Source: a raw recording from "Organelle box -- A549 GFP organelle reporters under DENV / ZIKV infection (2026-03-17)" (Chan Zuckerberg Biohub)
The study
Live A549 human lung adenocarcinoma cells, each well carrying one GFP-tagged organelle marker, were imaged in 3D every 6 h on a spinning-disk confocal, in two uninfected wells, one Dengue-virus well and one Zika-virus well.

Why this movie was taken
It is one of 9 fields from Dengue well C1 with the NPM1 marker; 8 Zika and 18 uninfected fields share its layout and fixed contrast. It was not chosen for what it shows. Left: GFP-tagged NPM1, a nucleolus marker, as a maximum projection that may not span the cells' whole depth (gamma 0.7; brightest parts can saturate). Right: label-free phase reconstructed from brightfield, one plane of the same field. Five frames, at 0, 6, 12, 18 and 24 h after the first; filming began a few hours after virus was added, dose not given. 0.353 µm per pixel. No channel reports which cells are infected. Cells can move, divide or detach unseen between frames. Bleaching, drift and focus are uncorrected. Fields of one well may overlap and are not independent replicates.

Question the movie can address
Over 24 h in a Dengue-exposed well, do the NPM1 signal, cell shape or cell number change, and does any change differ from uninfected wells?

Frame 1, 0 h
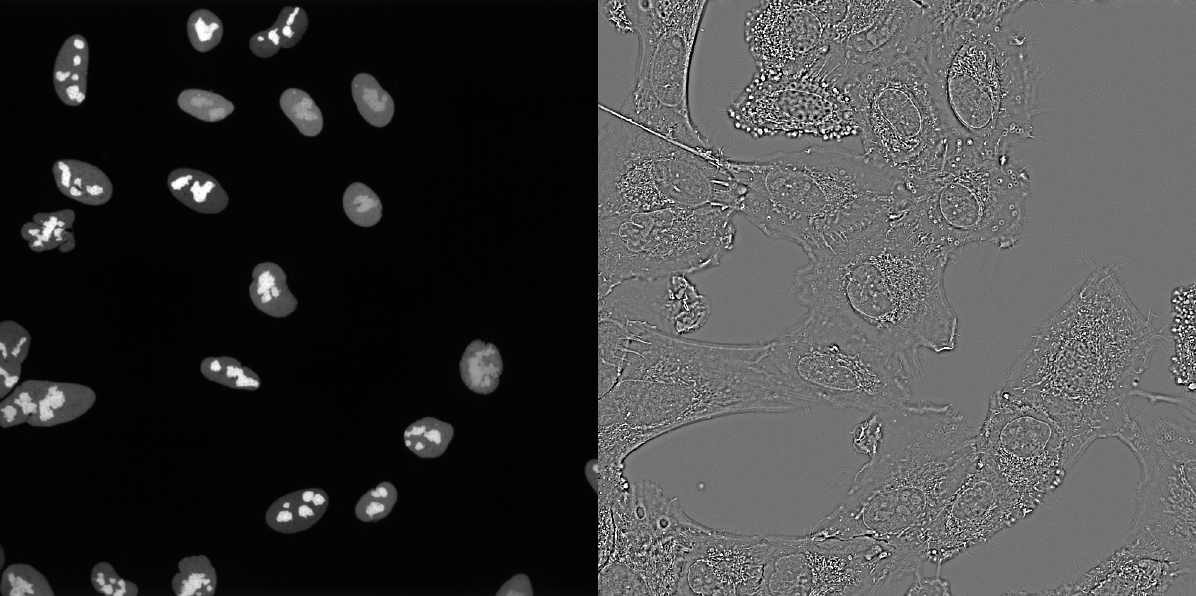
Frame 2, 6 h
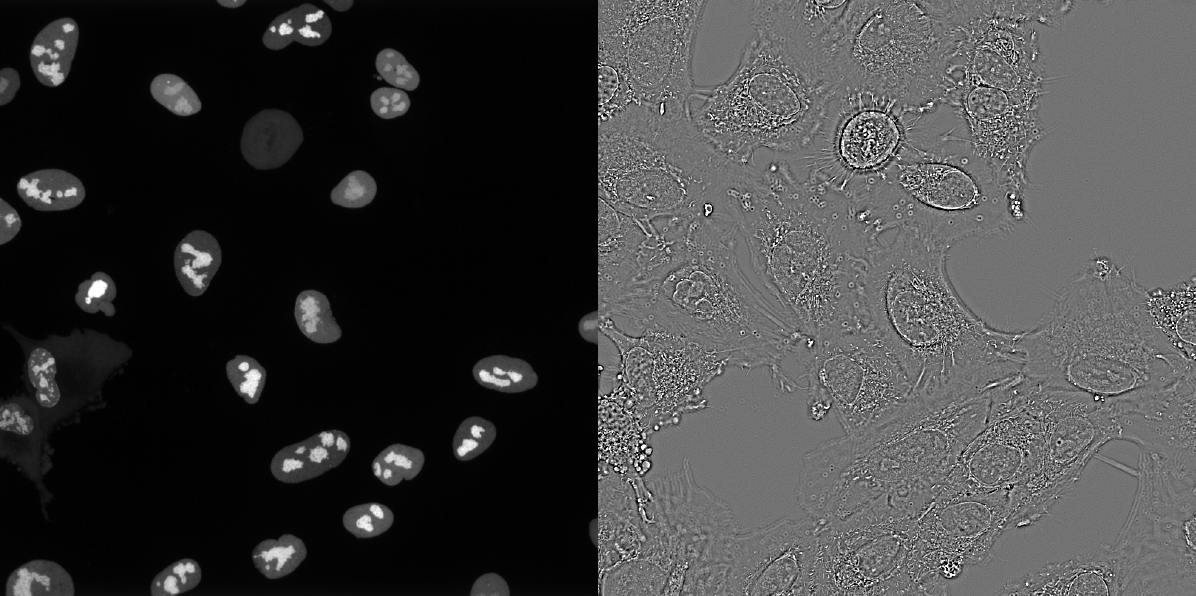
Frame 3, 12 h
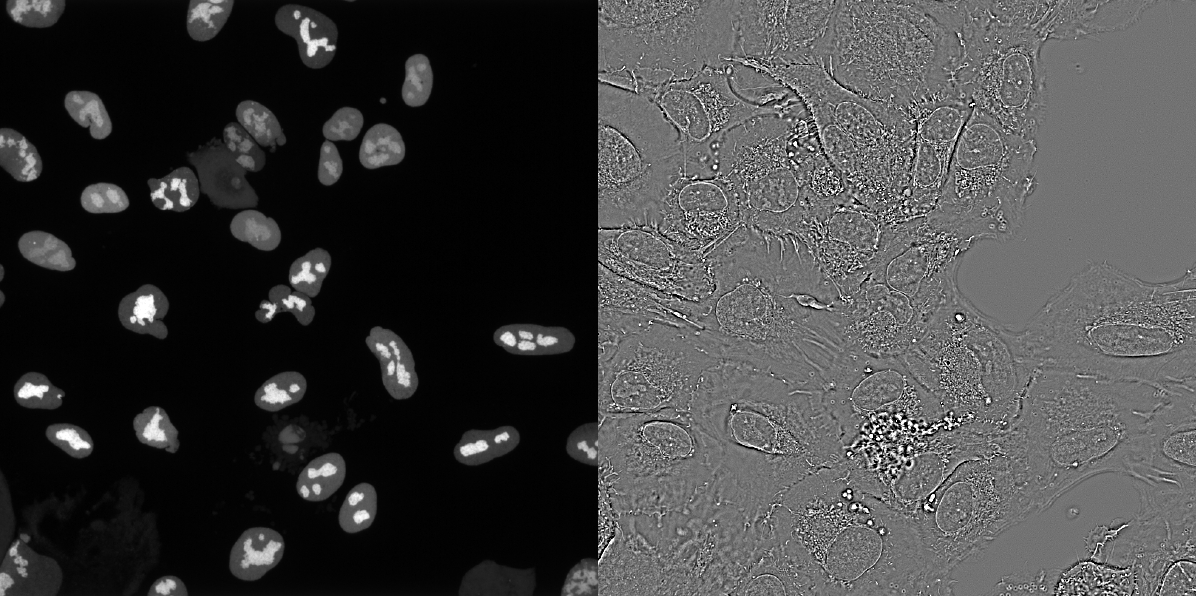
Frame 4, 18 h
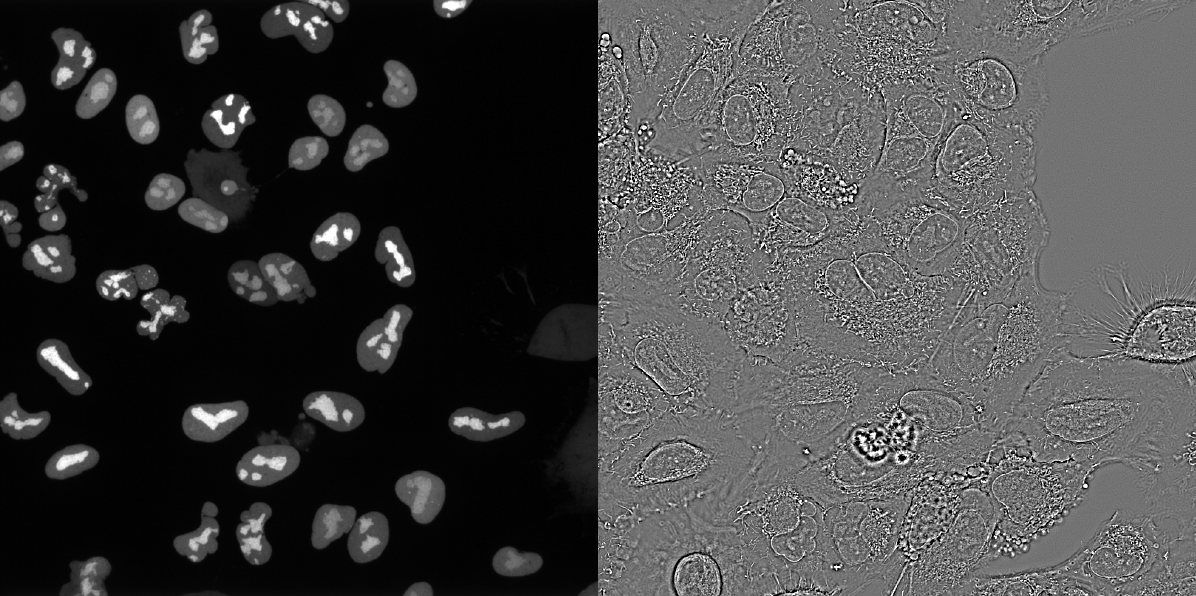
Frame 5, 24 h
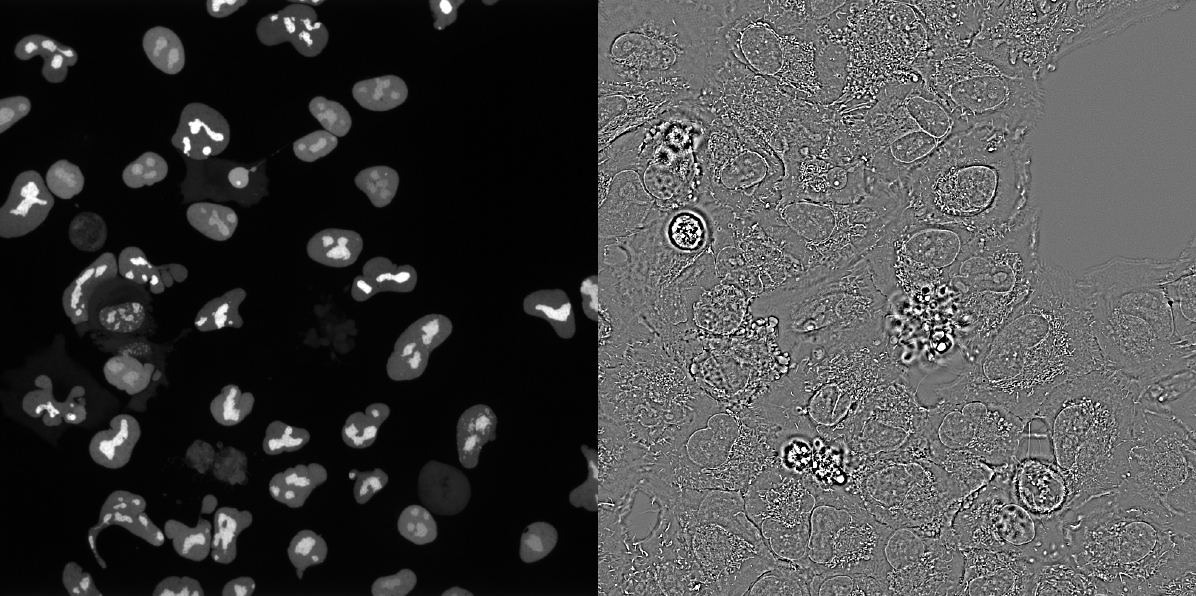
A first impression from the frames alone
A very small nucleus appears to build itself over about 12 h while its spread cytoplasm slowly gives up NPM1. Seen: at 12 h NPM1 fills a spread cell around a tiny, barely brighter body; at 18 h the body is larger with an inner bright spot; at 24 h it is a round, bright nucleus and the cytoplasm is dimmer. Known: after a normal mitosis NPM1 usually returns to nuclei and nucleoli within an hour or two, so this is slow. Inference: a daughter that received little chromatin has few nuclear pores and little volume, so import is limited by nuclear size and NPM1 stays in the cytoplasm until the nucleus swells. The inner spot raises a second question: whether NPM1 condensed around an rDNA-bearing chromosome or simply because its concentration passed a threshold without one. A repaired nuclear rupture is the main alternative but explains the growing body less well.

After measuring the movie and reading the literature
Tiny bridged nucleus slowly fills with nucleolar protein
In one cell, a very small nucleus-like body, tied by a thin thread to a neighbouring nucleus, grew over 12 hours and gathered a nucleolar protein while the protein in the surrounding cytoplasm fell by about half.

This is one cell in one Dengue-exposed field; none of five other movies shows the same event. There is no DNA or envelope label, and a test for a phase rim around the body failed to separate it from random placements, although it detected most ordinary nuclei. That the body is a nucleus is therefore an inference from its NPM1, its growth, its dense inner spot and its appearance by eye.

The change itself is firm. Between 12 and 24 h the body grows from about 3 to 7 µm and its concentration rises from 30 to 112, while cytoplasm falls from 20.7 to 8.7. Three thresholds give non-overlapping sizes. Nuclei across the field stay near 50, so bleaching is unlikely, and nothing in the body saturates. Maximum projection can exaggerate brightness of compact, thick structures and cannot give total protein; rounding or focus could alter the numbers. It would not easily create a threefold area gain with opposite cytoplasmic change. The movie is the whole five-frame record, with six-hour gaps.

The first reader missed a thread joining the body to a neighbouring nucleus at 18 and 24 h, far above random lines; it was not found at 12 h. An unequal division with a bridge is the best account (about 65%), but mitosis, sisterhood and chromatin in the thread are unseen. The body became brighter than its partner (112 against 67), so it did not merely equalise with it.

Comparisons are mixed. In four of four uninfected cases checked, post-mitotic haze was gone from that place six hours later, without secure tracking. One DENV_2 cell with no nucleus visible by eye kept its haze, 15.6 to 17.4, which supports import rather than decay as the cause of the fall. Against a special role for small nuclei, another DENV_2 cell with a large irregular nucleus kept faint haze over two frames, and one pair may have cleared slowly.

Why filling is slow is untested. Small surface, too few pores, late sealing, or rupture and repair of this nucleus would look alike. rDNA in the spot and any role of Dengue cannot be judged.

The record reports none of this. The nearest opened paper, PMC10322708, links pore-assembly and import defects in new micronuclei; PMC8605325 links micronucleus size with pore density. What remains new is only this one cell's filling course. It would need minute-scale imaging with DNA, lamin, pore and NLS markers.

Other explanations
Within the main explanation, size-limited import, defective pore or envelope assembly and late sealing cannot be told apart.
Rupture and repair of this small nucleus: about 15%; fits the bridge and refilling.
Rupture and repair of a normal-sized nucleus: about 8%. None is visible by eye, but the phase plane misses some nuclei (7-11 of 25-32 ordinary nuclei per frame failed the rim test), so absence is weaker evidence than first stated.
Micronucleus of a cell whose main nucleus is unseen: about 6%. Against: a main nucleus should show in GFP.
Dying cell or other: about 6%. Against: spread, area kept, body grows.
Dengue effect: cannot tell; one cell, one infected well, no infection marker. Lobed and fragmented nuclei also occur in uninfected wells.
Spot as true nucleolus or rDNA-free condensate: cannot tell.

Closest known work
PMC10322708 (opened, passages) is nearest: new micronuclei show pore-assembly defects correlated with import defects, before rupture. Same: a small new nuclear body with poor import. Differs: no NPM1 filling course or sole tiny nucleus in the passages read.
PMC8605325 (opened, passages): micronucleus size correlates with lamin B1 and pore density. Differs: single-chromosome micronuclei, no cytoplasmic emptying in passages read.
PMC7347108 (opened, passages): RFP-NLS marks intact micronuclei; no matching case found.
PMC12528419 (opened, searched words not found; abstract): daughter nuclei joined by chromatin bridges.
PMC9957731 (opened, passages): unequal nuclei from asymmetric mitosis; no import kinetics found.
PMC10097779 (opened, passages): rDNA and nucleoli, background only.
PMC8080619 (not opened): micronucleus rupture review.
Left as new: only the three-point NPM1 course in one cell with a tiny, bridged nucleus-like body.

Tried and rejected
Withdrawn: that the body overshoots normal nucleoplasm. It is above all 43 other nuclei at 24 h in its field (maximum 104), but 26 of 468 nucleus-frames at 12-24 h in the five movies measured reach 112 or more, including uninfected wells.
Withdrawn: that phase measurement confirms a nuclear outline.
Not used: drift registration, inconsistent; summed 'total NPM1' and import constants, because a maximum projection is no total and masks included neighbours.
The automated dim-cytoplasm search found known cases but also nuclear rims, so it was read by eye.
The automatic internal-body check in the DENV_2 cell gave maxima of 1.62/1.45/1.39x median. The first is as high as the real body's 12 h ratio and the source was not located, so 'nucleus-free' rests on eye inspection.

